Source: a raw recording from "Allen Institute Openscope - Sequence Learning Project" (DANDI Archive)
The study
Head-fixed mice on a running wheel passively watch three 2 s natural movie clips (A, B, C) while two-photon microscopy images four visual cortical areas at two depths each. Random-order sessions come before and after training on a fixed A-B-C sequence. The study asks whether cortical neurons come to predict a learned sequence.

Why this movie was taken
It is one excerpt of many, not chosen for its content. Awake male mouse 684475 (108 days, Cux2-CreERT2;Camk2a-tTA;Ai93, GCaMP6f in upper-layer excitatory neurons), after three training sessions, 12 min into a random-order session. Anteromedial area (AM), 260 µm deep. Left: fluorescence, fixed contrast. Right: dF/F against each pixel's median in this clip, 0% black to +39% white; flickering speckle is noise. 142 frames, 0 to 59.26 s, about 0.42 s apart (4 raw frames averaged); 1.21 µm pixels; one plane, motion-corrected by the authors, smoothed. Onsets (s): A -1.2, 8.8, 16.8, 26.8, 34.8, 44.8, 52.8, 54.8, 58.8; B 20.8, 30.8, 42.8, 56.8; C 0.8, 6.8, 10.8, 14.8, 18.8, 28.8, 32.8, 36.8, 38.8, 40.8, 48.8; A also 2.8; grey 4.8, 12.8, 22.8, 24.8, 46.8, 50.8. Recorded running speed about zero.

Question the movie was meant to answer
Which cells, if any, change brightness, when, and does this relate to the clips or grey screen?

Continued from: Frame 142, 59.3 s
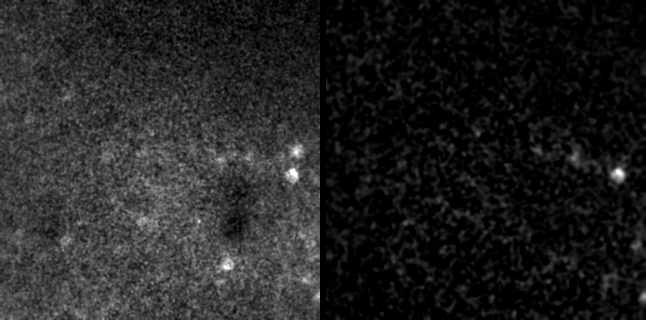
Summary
Upper-layer excitatory neurons in this patch of AM fire sparsely. Spikes admit calcium, GCaMP6f brightens, and the signal decays as calcium is cleared. Most somata stayed near baseline throughout, and no clip or grey period recruited the population. Instead, single neurons took turns. The burst cell beside the vessel fired strongly at 2.9 and 4.6 s, both within one A clip, and weakly in the A at 44.8 s; a distant cell fired only at 4.6 s. The middle neuron fired 0.6 to 0.7 s into the first two grey periods (5.5, 13.4 s) but not the later ones. A field-edge neuron fired from 7.6 s in C through the next A, again at 11.8 s in C, and at 55.5 s in A. A far neuron rose at 7.6, 11.8, 19.8, 37.8 and 49.6 s, each time 0.8 to 1.0 s into C.

The neuron beyond the vessel was the most active. It was strongly raised from 14.3 s for about three seconds, from 23.5 to 26.9 s, around 42 s, at 45.4 s, from 47.5 to 49.6 s and at 59.3 s. Far-corner activity appeared at 43.3 and 53.8 s.

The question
The movie shows which cells brighten and when, and for one of them a relation to a clip. The far neuron rose about 0.8 to 1.2 s into most of eleven C clips, strongly or weakly, and at that phase in no A, B or grey; shuffling the stimulus labels rarely matches this (p about 0.005, allowing for the number of cells and stimuli tested). It failed clearly at 0.8, 28.8 and 40.8 s. Such brief, well-timed episodes of variable size are typical of natural-movie responses in V1 (PMC8397750). For the other cells no reliable relation is established. The neuron beyond the vessel became strongly active in three of five grey periods (14.3, 23.5 and 47.5 s), but not in the first or last, and also in C (42.0 s) and A (45.4, 59.3 s). B recruited little. Few repeats, 0.42 s frames and missed spikes limit the test: in this mouse line at wide field only about a sixth of single spikes are detected (PMC8060029). Resting cells held their contrast, so focus shifts are not a main concern.

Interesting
1. One neuron probably encodes a scene in C rather than a learned prediction. In the same mouse a week earlier, before training, a neuron at the same place rose at the same phase in all twelve C clips shown, and in no other stimulus; a weaker version appears the day after this movie. I am fairly confident of the tuning, less so that it is one cell across days. Test by aligning full sessions and comparing C after B with C after other stimuli.

2. The neuron beyond the vessel entered active states of two to three seconds at irregular intervals, sometimes spanning stimulus changes, with nearby processes brightening at their onset (24.0, 47.5 s), probably dendrites invaded by spikes. The states are real, because the bright cell beside it stayed steady. It burst after B was followed by A or grey (23.5, 45.4, 59.3 s) and not by C, but at the same place the next day two B-to-A changes brought no burst, so a response to broken expectation is doubtful. Slow recurrent or state-dependent drive is likelier. Test against pupil and facial movement, and in prolonged grey.

3. Some somata are bright at rest but show no transient, notably the one beside that neuron and one below the vessel. They may hold more sensor, have high resting calcium or be unhealthy; the movie cannot separate these. Test with longer recordings, a calcium-independent excitation wavelength, and histology for sensor-filled nuclei.

